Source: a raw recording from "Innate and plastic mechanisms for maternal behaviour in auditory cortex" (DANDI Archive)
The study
The authors image calcium in excitatory or inhibitory neurons of the auditory cortex of female mice while playing pure tones, recorded pup distress calls, or calls morphed in tempo. They compare pup-naive virgins with virgins co-housed with a mother and litter, asking how much cortical sensitivity to pup calls is innate and how experience and oxytocin shape it.

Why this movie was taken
It samples inhibitory neurons in the left auditory cortex of a pup-experienced (co-housed) virgin, C57BL/6, in vivo, during pup calls. The session label lists calls j1a, j8a and j3a; the notes class j1a and j3a as non-prototypical (not the most common inter-syllable interval), j8a is unclassified. Sound times are not stored. Two-photon imaging, one grey panel; a cell brightens as calcium rises with firing; the indicator is not named. Clip 0 to 58.62 s, 230 frames at about 3.9 per second, from raw frames 756-989 of 1220. A centred 5-frame running mean (1.3 s) blurs fast changes; 1.1 px smoothing; fixed contrast, gamma 0.85; enlarged 1.5-fold. Motion and bleaching are uncorrected; flickering grain is photon noise. Scale not recorded; the picture may be rotated or mirrored.

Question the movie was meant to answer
Do inhibitory neurons in an experienced female's auditory cortex change in brightness while pup calls are played, and if so which cells and when?

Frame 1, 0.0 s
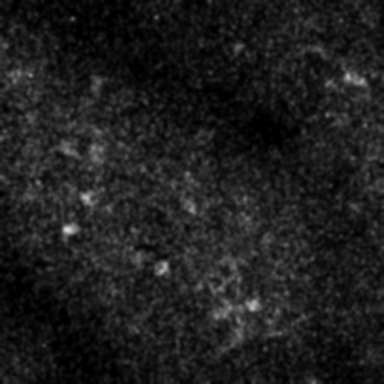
Inhibitory interneurons of the left auditory cortex are at low apparent activity here, with a few compact cell bodies standing out from a dim mesh of dendrites and axons. These GABA-releasing cells are a minority in cortex. Their spikes open voltage-gated calcium channels, so indicator brightness follows recent firing, smeared over about a second by calcium clearance, the indicator and the frame averaging. In auditory cortex generally, thalamic and local excitatory input drives interneurons, whose inhibition sharpens the timing and selectivity of excitatory cells. Pup calls are trains of syllables, and co-housing may retune how this inhibition follows their tempo; the recording asks which cells respond.

The brightest somata include two neighbouring cells, another faintly ring-shaped one, as expected if the indicator is kept out of the nucleus, and a small cluster beside thin, branching processes that are probably dendrites. Brightness in a single frame could mean ongoing firing, strong indicator expression or good focus, so these cells cannot yet be called active. Other somata barely rise above the neuropil and may be quiet or out of focus. The dark patches are probably vessels or their shadows, or poorly labelled tissue. With no sound times, any later rise can be dated but not tied to a particular call.

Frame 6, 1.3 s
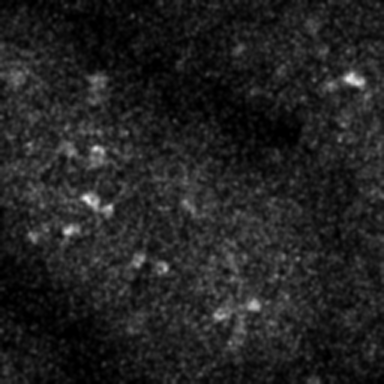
Several interneurons begin to brighten together over this second, most simply because they have started to fire in a shared burst that lets calcium in faster than it is cleared. The far-right cell leads, reaching half its rise by about 1.0 s, and the larger of the two touching somata on the left follows at about 1.3 s with its smaller partner, which now emerges from the neuropil. A faint cell farther left, the soma above the touching pair and the partner of the ring-shaped cell also strengthen. The averaging would turn even an abrupt step into such a ramp, so the true onset could be sharper.

Cells this far apart need a common drive, and shared auditory input or a change in arousal could both supply it. The interneuron just below the pair hardly changes, so the recruitment is selective. The finest outlines, such as thin processes and the edges of faint somata, flicker with photon noise and should not be read as tissue moving in depth, because the neuropil as a whole keeps its pattern. A movement would also have to favour some cells and spare their neighbours.

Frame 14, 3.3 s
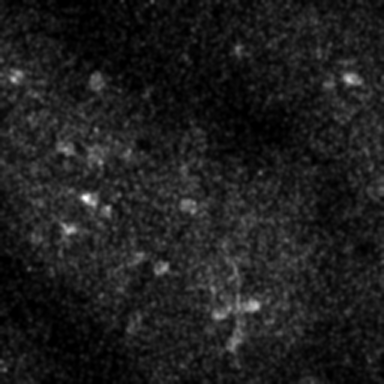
The touching pair completes a brief rise and fall that fits a short burst of firing followed by calcium clearance, and it does so in step with distant interneurons. Both somata of the pair peak at about 2.0 s and fall to half by about 3.1 s. The far-right cell peaks at about 1.8 s and is half-way down by 2.8 s, and the faint cell farther left follows much the same course. The larger soma takes about a second to fall to half, which is what pumps, buffers and indicator kinetics would give once spiking stops, with the frame averaging adding some of that width.

The soma above the pair peaks earlier, at about 1.3 s, and is back down before the others, while the soma near the upper left barely joins. The burst therefore recruits cells to different degrees and with different timing. Faint outlines and thin processes still vary from moment to moment, as photon noise would make them, but the neuropil pattern around these cells holds, so firing explains this event better than a change of focus. Nothing here says whether a call or a change in the animal's state set it off.

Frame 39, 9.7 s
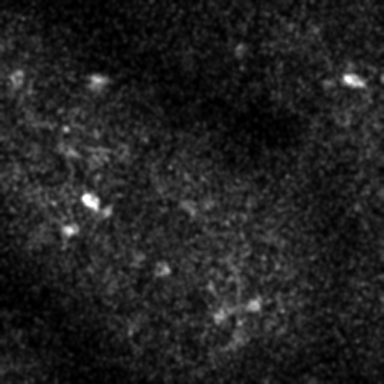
The larger touching soma, the far-right interneuron and the soma near the upper left fire again together after about five quiet seconds. All three stay close to baseline from about 3.8 to 8.4 s, then climb steeply, the first two reaching half their rise at about 9.2 s and the upper-left soma at about 9.5 s. The smaller touching soma gains only a little, so this burst uses a different mix of cells from the one at 2 s.

In the quiet interval other interneurons take modest turns: the upper-left edge cell and both members of the lower central pair near 5 s, then the interneuron below the touching pair from about 6 s. The long process in the lower cluster stands out most near 6.4 s. This could be calcium entering a dendrite, or a slight displacement of a very thin structure.

As the shared rise begins, the whole tissue slips sideways by less than a tenth of a soma's width, at about 9.5 s. Such a small slip cannot make somata this bright, but it may mean that the animal moved, so arousal or motor input is as plausible a drive as sound.

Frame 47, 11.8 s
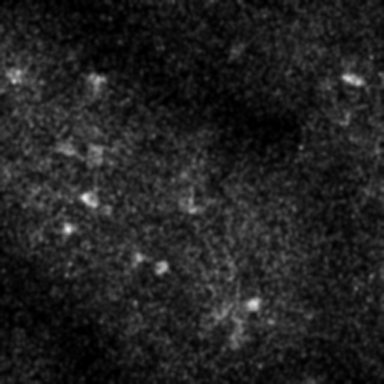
The larger touching soma, the far-right interneuron and the upper-left soma end their shared calcium rise, as expected if common input stops and pumps clear the load. The larger soma and the far-right cell peak at about 10.2 s, the former falling to half by 11.3 s and the latter by 11.5 s, with the upper-left soma falling alongside. The larger soma again takes about a second to fall to half, as it did after the first burst, so the same clearance may be at work each time.

As the larger soma falls below display saturation, its darker interior shows, probably its nucleus, from which many indicators are excluded. The right member of the lower central pair brightens a little as the three decline. The outlines of dimmer somata and processes vary within photon noise, and the surrounding neuropil keeps its pattern, so a change of focus is not needed to explain the fall. Firing followed by calcium clearance is probable, without proof that a call drove it.

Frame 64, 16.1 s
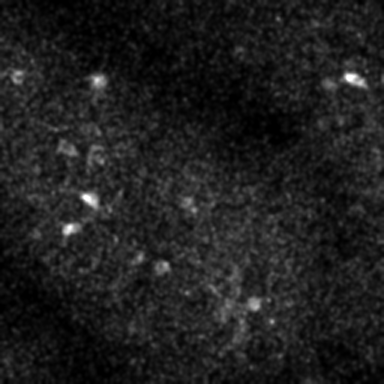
Two sets of interneurons fire in turn. While the larger touching soma, the far-right cell and the soma near the upper left rest at baseline from about 12.3 to 13.8 s, the upper-left edge cell and the right member of the lower central pair rise to clear peaks at 13.3-13.6 s. The left member of that pair and the central soma also rise, and by 14.1 s the neuropil as a whole is about 15% brighter. The first set then returns, reaching half its rise at 14.3 s and peaking together at 15.4 s as the second set fades.

The neuropil glow, which pools the calcium of many dendrites and axons, suggests that a wider part of the network was active around the second set. Cortical interneurons inhibit one another, so one set could suppress the other. They could also respond in opposite directions to a shift in arousal: in mouse auditory cortex, somatostatin and other neurons can be either raised or lowered by arousal (PMC10216262). The dendrites and vessels do not change with the switch, so tissue movement does not explain it well. The sets' subtypes and any call response remain unknown.

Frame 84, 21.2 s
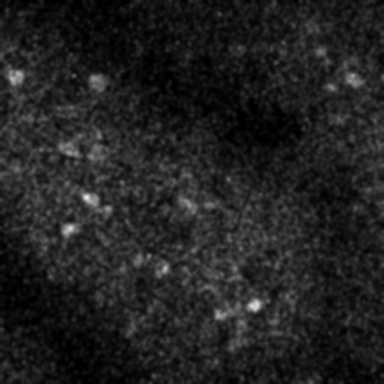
The larger touching soma, the far-right interneuron and the soma near the upper left clear their calcium and fall quiet together. They drop through half at about 16.6-16.9 s and reach baseline by about 18 s, where they stay, apart from slight variation, to 21.2 s. The smaller touching soma hardly changes. The neuropil also sinks to a low near 17 s, so the wider network is quieter too.

Only modest activity appears elsewhere. The right member of the lower central pair is raised from about 16.4 to 19.7 s, the central soma rises a little around 19.2 s, and the upper-left edge cell begins to brighten after 20.5 s. These staggered rises suggest that the second set is not driven as one unit, and its members may receive partly separate inputs. The bright right cell of the lower cluster stays nearly steady, which fits high indicator expression or tonic firing as well as any burst. Small changes in the outlines of dim somata are within photon noise here and are no evidence of a new focal plane.

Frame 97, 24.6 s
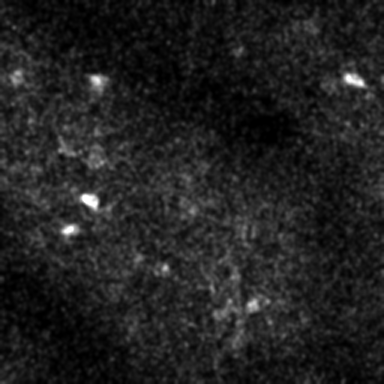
The larger touching soma, the far-right interneuron and the soma near the upper left fire together again, this time building slowly. They begin to rise at about 22 s, pass half by about 23.5 s and are bright by 24.6 s, a gradual climb that suggests firing accumulating over several seconds rather than a single volley. The smaller touching soma stays at baseline, so touching its active partner is not enough to recruit it.

The upper-left edge cell peaks just before, at about 21.8 s, and is down by half at 22.3 s, and the left neighbour of the soma above the pair peaks at about 22 s. These cells again turn off as the first set turns on, as at 13-15 s, which fits mutual inhibition or opposite sensitivity to the animal's state.

The interneuron below the touching pair joins late, rising through half at about 23.6 s to a peak at 24.6 s. The process in the lower cluster is distinct near 23 s, but the neuropil pattern does not shift as the somata brighten, so a change of depth is not a good explanation. No call can be assigned.

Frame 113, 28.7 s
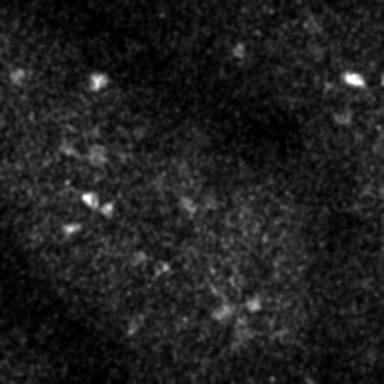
The co-active interneurons now separate. The far-right cell and the soma near the upper left climb to their strongest calcium signals so far, at about 27.6 and 28.2 s, while the larger touching soma loses more than half of its rise between 24.6 and 28.4 s. A single change in focus or a single shared drive could not easily push these cells in different directions, so each must also have inputs of its own.

The smaller touching soma brightens mainly between 27.4 and 28.7 s, as its larger partner declines. A burst of firing is the simplest reading. The left cell of the lower cluster gains slightly at the same time, and a small soma on the far side of the dark, probably vascular, band starts to rise.

The interneuron below the pair is bright at 24.6 s, dips near 25.3 s, returns at 27 s and falls to baseline by 28.4 s as the smaller soma peaks. Inhibition between them could produce that alternation, though one exchange cannot show it. Changes in the edges of dim cells are no larger than photon noise makes them.

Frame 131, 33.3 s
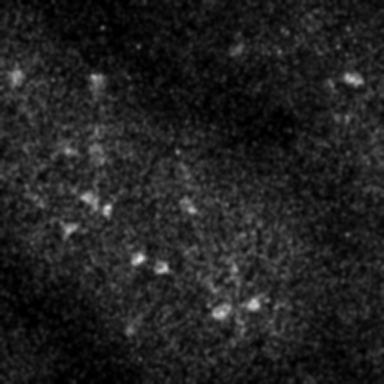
One group of interneurons switches off and a different group comes on. The far-right cell, the soma near the upper left and the larger touching soma fall sharply between about 29.9 and 30.7 s, close enough in time to suggest that a shared drive ended and calcium was cleared. The small soma beyond the dark band peaks as they drop, at about 29.7 s, and fades over the next three seconds.

The right member of the lower central pair then rises from about 30.5 s to a peak near 32.8 s. The left member joins at about 32.5 s and climbs steeply to 33.3 s. The left cell of the lower cluster and the smaller touching soma brighten with it, while the larger soma and far-right cell remain at baseline. Firing and calcium entry explain these separated rises most simply.

The smaller touching soma therefore keeps company with a distant cell while its touching partner is silent. This points to shared input that selects by cell type or wiring rather than by closeness. The neuropil pattern does not change as the groups swap, and no call response can be assigned.

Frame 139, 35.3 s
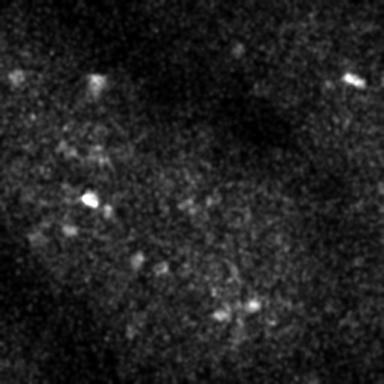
The larger touching soma, the far-right interneuron and the soma near the upper left are recruited together once more. The far-right cell passes half its rise at about 34.0 s, the larger soma at 34.3 s and the upper-left soma at 34.6 s, an order that, with the averaging, is too close to show which leads. The smaller touching soma and the left cell of the lower cluster were already up and stay raised, so the two groups now overlap. The faint cell farther left starts to join after about 34.8 s.

The left member of the lower central pair passes its peak of about 33.5 s and declines gradually, still clearly raised at 35.3 s; its slow fade fits firing that tapers while calcium is cleared. The right member fades too.

The tissue slips sideways slightly, by less than a tenth of a soma's width, at 34.0-34.6 s, just as the shared rise begins, as it did near 9.5 s. This could mean that body movement or arousal accompanies these bursts. The slip is too small to produce the somatic rises.

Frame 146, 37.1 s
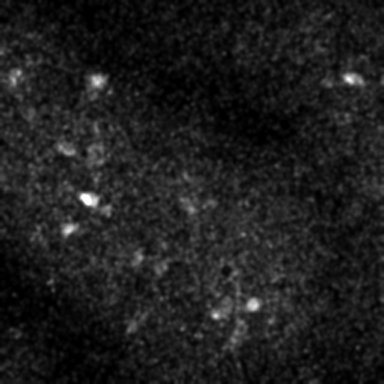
The shared burst reaches its height and now includes more interneurons. The larger touching soma peaks at about 36.1 s, near display saturation, with the upper-left soma at 36.3 s. The smaller touching soma and the faint cell farther left also peak near 36 s, and the left cell of the lower cluster stays raised. Their joint rise fits a common excitatory drive reaching several interneurons, each filling with calcium as it fires.

The far-right cell does not keep exact step: it peaks earlier, near 35.1 s, and is already fading by 36.9 s. The lower central pair sinks toward baseline as the others peak, repeating the opposition between these cells. The interneuron below the touching pair rises modestly from 35.8 to 36.3 s.

Small dark gaps and the outlines of dim somata shift about in these frames, but such detail is at the limit set by photon noise and does not show that a new layer has come into view. By 37.1 s the smaller touching soma is close to baseline and the larger one has begun to fall.

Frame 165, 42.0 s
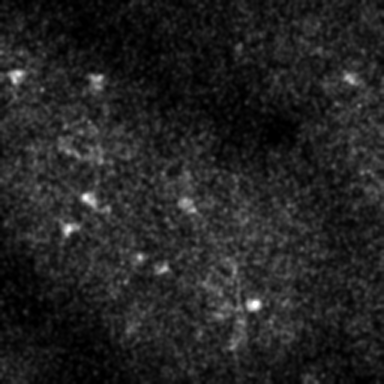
The larger touching soma, the far-right interneuron and the soma near the upper left finish their burst and clear their calcium. They fall through half by about 36.9-37.6 s and are at baseline by 38.4 s, together with the smaller touching soma and the faint cell farther left. The larger soma takes about 1.3 s to fall to half, in line with clearance after firing stops.

With that set quiet, the other cells come up slowly. The upper-left edge cell is slightly raised from about 38 s and climbs after 41 s, the right member of the lower central pair is modestly raised from about 38 to 40 s and beyond, and the left member rises near 41.5 s. By 42.0 s the central soma and the right cell of the lower cluster have also brightened, and the neuropil has risen by about a fifth within a second.

This last change differs from the earlier bursts, because the surrounding dendrites and axons brighten along with selected somata. It looks like a broader wave of network activity, probably under way through many unresolved processes. Its trigger, sound or internal state, is not recorded.

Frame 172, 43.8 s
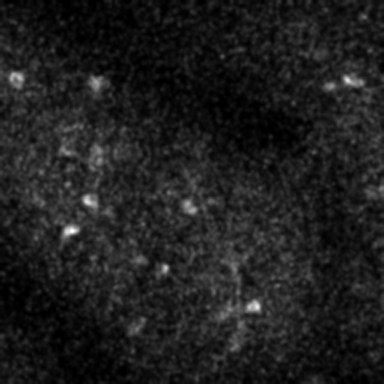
A broad wave of activity sweeps this patch of cortex and fades within about two seconds. The neuropil reaches its brightest so far at about 42.5 s, about a quarter above its usual low level. The central soma peaks with it at about 42.7 s, its strongest rise so far, and the right cell of the lower cluster, the upper-left edge cell, the upper-left soma and the interneuron below the touching pair also brighten. All but the last have largely faded by 43.8 s.

Neuropil calcium pools many dendrites and axons, so a joint rise suggests widespread synaptic input. The larger touching soma and the far-right interneuron, so prominent in earlier bursts, hardly respond. The two sets therefore seem to follow different drives, as different interneuron subtypes might.

The tissue slips sideways by less than a tenth of a soma's width at about 43.8 s, after the wave has peaked, so movement did not cause it. The companion soma beside the far-right cell begins to brighten at about that time. A small displacement cannot be ruled out for this dim cell.

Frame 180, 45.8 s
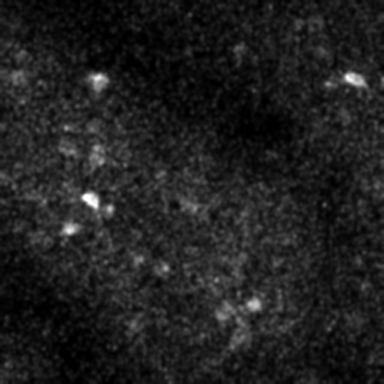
The interneurons hand over again, from the cells of the broad wave to the set led by the far-right cell, the larger touching soma and the soma near the upper left. The central soma falls to baseline by about 44.5 s and the upper-left edge cell by about 45 s. The far-right cell and upper-left soma are already rising at 44.0 s, the larger soma follows from about 44.5 s, and all three strengthen to 45.8 s. Renewed firing that loads calcium steadily is the simplest cause.

The companion soma beside the far-right cell makes a brief rise of its own, peaking near 44.3 s and half faded by about 45.3 s. The interneuron below the touching pair climbs to a peak near 45.3 s and then dims as the larger soma keeps rising, so the cells in this corner do not share one drive.

The smaller touching soma and the left cell of the lower cluster remain near baseline until almost the end, so this recruitment again starts in only one part of the population. The long process is clear near 44.8 s, but as a thin structure it says little about what the somata are doing.

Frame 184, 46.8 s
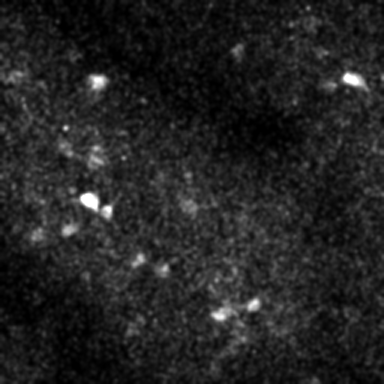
Within a second the burst spreads to almost all the interneurons that have fired with these cells before. The smaller touching soma, the left cell of the lower cluster and the faint cell farther left all rise steeply from about 46.1 s and are bright by 46.8 s. They join the larger touching soma, the far-right cell and the soma near the upper left, which are near or at their strongest so far. The soma above the touching pair and the left member of the lower central pair also gain.

This is the widest recruitment so far, and the latecomers rise almost together although they lie well apart. A second, stronger input could bring them in, or growing excitation could carry them past threshold. Electrical coupling can synchronise cortical interneurons (PMC5511827), but widely separated cells argue for common input instead.

The interneuron just below the pair falls while its neighbours rise, and the upper-left edge cell is low, so the tissue is not simply brightening everywhere. The larger soma is saturated on the display, which hides any further rise.

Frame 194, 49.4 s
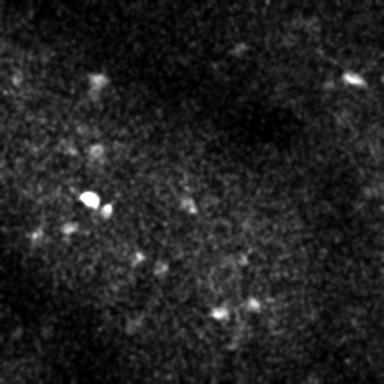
The recruited interneurons keep firing, with one brief shared lull. The smaller touching soma, the left cell of the lower cluster, the faint cell farther left and the left member of the lower central pair all weaken toward about 48.1 s and recover by 48.6-49.1 s. The neuropil dips and returns with them. Cells so far apart dipping together fits a pause in a common drive, with calcium partly cleared and then reloaded, and is hard to explain by anything local to one cell.

The larger touching soma stays saturated throughout, which fits sustained calcium but would also hide a dip of this size. The far-right cell and the soma near the upper left fall somewhat after 47.1 s, the far-right cell recovers part way by 48.6 s, and both drop toward 49.4 s. These two therefore begin to leave the burst while the others are still at full strength, as they would if two groups shared only part of their input.

The soma above the pair and the central soma are also raised near 48.6-49.1 s. Without sound times, the lull could be a gap between calls or a fluctuation of internal state.

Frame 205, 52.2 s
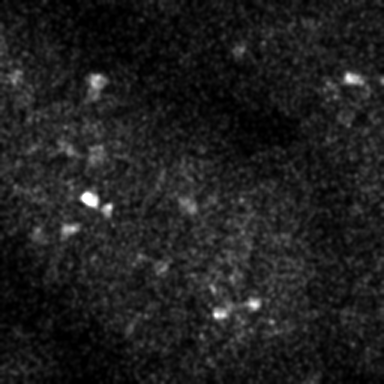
The interneurons dip together a second time and then recover unequally. The far-right cell and the soma near the upper left are low at about 49.7-50.2 s and rebound by 51.2-51.7 s, and the smaller touching soma dips near 50.2 s and returns over the same interval, all weakening again by 52.2 s. The left cell of the lower cluster shows a shallower dip. With the lull near 48 s, this makes the long burst look like several pulses about 2 s apart, as a drive arriving in bouts would produce.

Not every cell returns. The left member of the lower central pair falls from a clear peak at 49.1 s almost to baseline by 50.2 s and stays there, while its partner was barely raised. The faint cell farther left declines throughout. Either input to these cells has ended or inhibition from the active cells is holding them down.

The larger touching soma stays at or near saturation, which fits sustained calcium but hides moderate changes. A repeated pulse could reflect trains of calls, but no sound times are available to test that.

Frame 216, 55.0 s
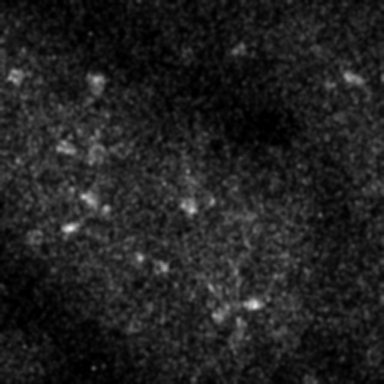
The long shared burst ends cell by cell, as expected if input is withdrawn and calcium is pumped out. The left cell of the lower cluster falls first, through half at about 52.5 s and nearly to baseline by 53.2 s. The smaller touching soma follows over about the same time and reaches baseline by 54.8 s. The larger touching soma passes half at about 53.5 s and is at baseline by 54.8 s. The far-right cell is quiet by 54.3 s, and the soma near the upper left is last to go.

The larger soma takes nearly two seconds to fall to half, longer than after its brief bursts, but its peak was clipped by the display. A heavier calcium load, slower clearance or gradually tapering firing could all contribute.

As these cells decline, the left member of the lower central pair rises briefly, peaking at about 53.8-54.3 s and fading by 54.8 s, and the central soma brightens to about 54.8 s. This is the familiar exchange between the two sets. The neuropil pattern is unchanged while it happens, so firing explains it better than tissue movement.

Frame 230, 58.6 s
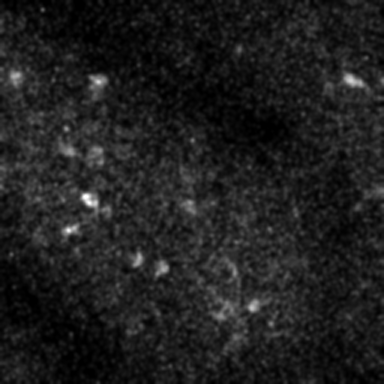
A second broad wave passes through the network while the earlier burst cells stay mostly quiet. The neuropil brightens to a peak near 56.1 s and again near 57.6 s. The central soma, the right cell of the lower cluster, the lower central pair, the soma above the touching pair and its left neighbour are raised with it, and the upper-left edge cell is bright near 57.9 s. The faint cell farther left makes a short rise near 55.8 s. As in the wave near 42.5 s, many dendrites and axons seem to take part, and the larger touching soma and the far-right interneuron do not.

The larger touching soma stays near baseline until about 57.3 s and then begins to climb, with smaller gains in the far-right cell and the soma near the upper left by 58.6 s. This is the usual hand-over to that set, cut off by the end of the clip.

Over the whole clip, individual interneurons rise and fall far more than photon noise allows, and the tissue shows no change in structure that would account for it. They are therefore probably active, but with no sound times none can be called a pup-call responder.

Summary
Inhibitory interneurons release GABA and, in auditory cortex generally, sharpen the timing and selectivity of excitatory cells. Their spikes admit calcium, which brightens the indicator until pumps clear it. Here they work in groups. The larger touching soma, the far-right interneuron and the soma near the upper left rise together, peaking at about 10, 15.4, 24-28 and 35-36 s and over a long burst from about 46 to 53 s, with a first burst at 2 s that the upper-left soma barely joins. They are quiet together at about 4-8, 12-14, 18-21, 31-33.5, 38.4-43 and 55-57 s. The smaller touching soma, the left cell of the lower cluster and the faint cell farther left form a second, overlapping group, strongest at 46.5-52 s. The central soma, the right cell of the lower cluster, the upper-left edge cell and the right member of the lower central pair tend to brighten when the first group is quiet, most clearly at 13-14, 42-43 and 55-58 s, when the neuropil also rises by about 15-25%. In the larger soma, falls to half take about 1-2 s, as clearance after firing would. Dendrites, vessel gaps and neuropil look alike whether the first group is bright or dim, so movement in depth does not explain the swings; somata about 10 µm across change little with a few micrometres of it (PMC7318612). Changes in fine outlines are mostly photon noise. A small or brief depth shift cannot be excluded.

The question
Yes for brightness, not answerable for call responses. At least ten interneurons change well beyond photon noise; the first and second groups reach at least twice their quiet level. The times are those above. The left member of the lower central pair peaks near 33.5 s and is down by half at about 35.6 s. No sound times are stored, so none of these rises can be tied to a call, and arousal or movement could drive them. With one animal and no naive comparison, the clip says nothing about experience or oxytocin.

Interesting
1. Two sets of interneurons alternate, and only one rises with the neuropil. They could be subtypes that inhibit each other, or respond in opposite directions to the animal's state; in mouse auditory cortex, somatostatin and other neurons can be raised or lowered by arousal (PMC10216262). Confidence is high in the pattern, low in its cause. Staining for parvalbumin, somatostatin and VIP after imaging would test this.

2. The tissue slips sideways, by less than a tenth of a soma's width, near the start of some first-group bursts, clearest at 9.5 and 34 s. The animal may move as these cells fire, so the drive could be motor or arousal input rather than sound. Confidence is low to moderate, since the slips are tiny and not every burst has one. Record running, pupil size and sound times.

3. The smaller touching soma follows the distant left cell of the lower cluster (correlation 0.90) more closely than the partner it touches (0.75), and at 33 s it fires with the former while the latter is silent. Shared input or cell type may matter more than contact. In mouse somatosensory cortex, about a fifth of nearby interneuron pairs tested were electrically coupled (PMC5511827), so coupling of the touching pair is possible but not needed. Confidence is moderate for the pattern, as saturation of the larger soma lowers its correlation. Faster imaging without clipping, then paired recordings, would test it.

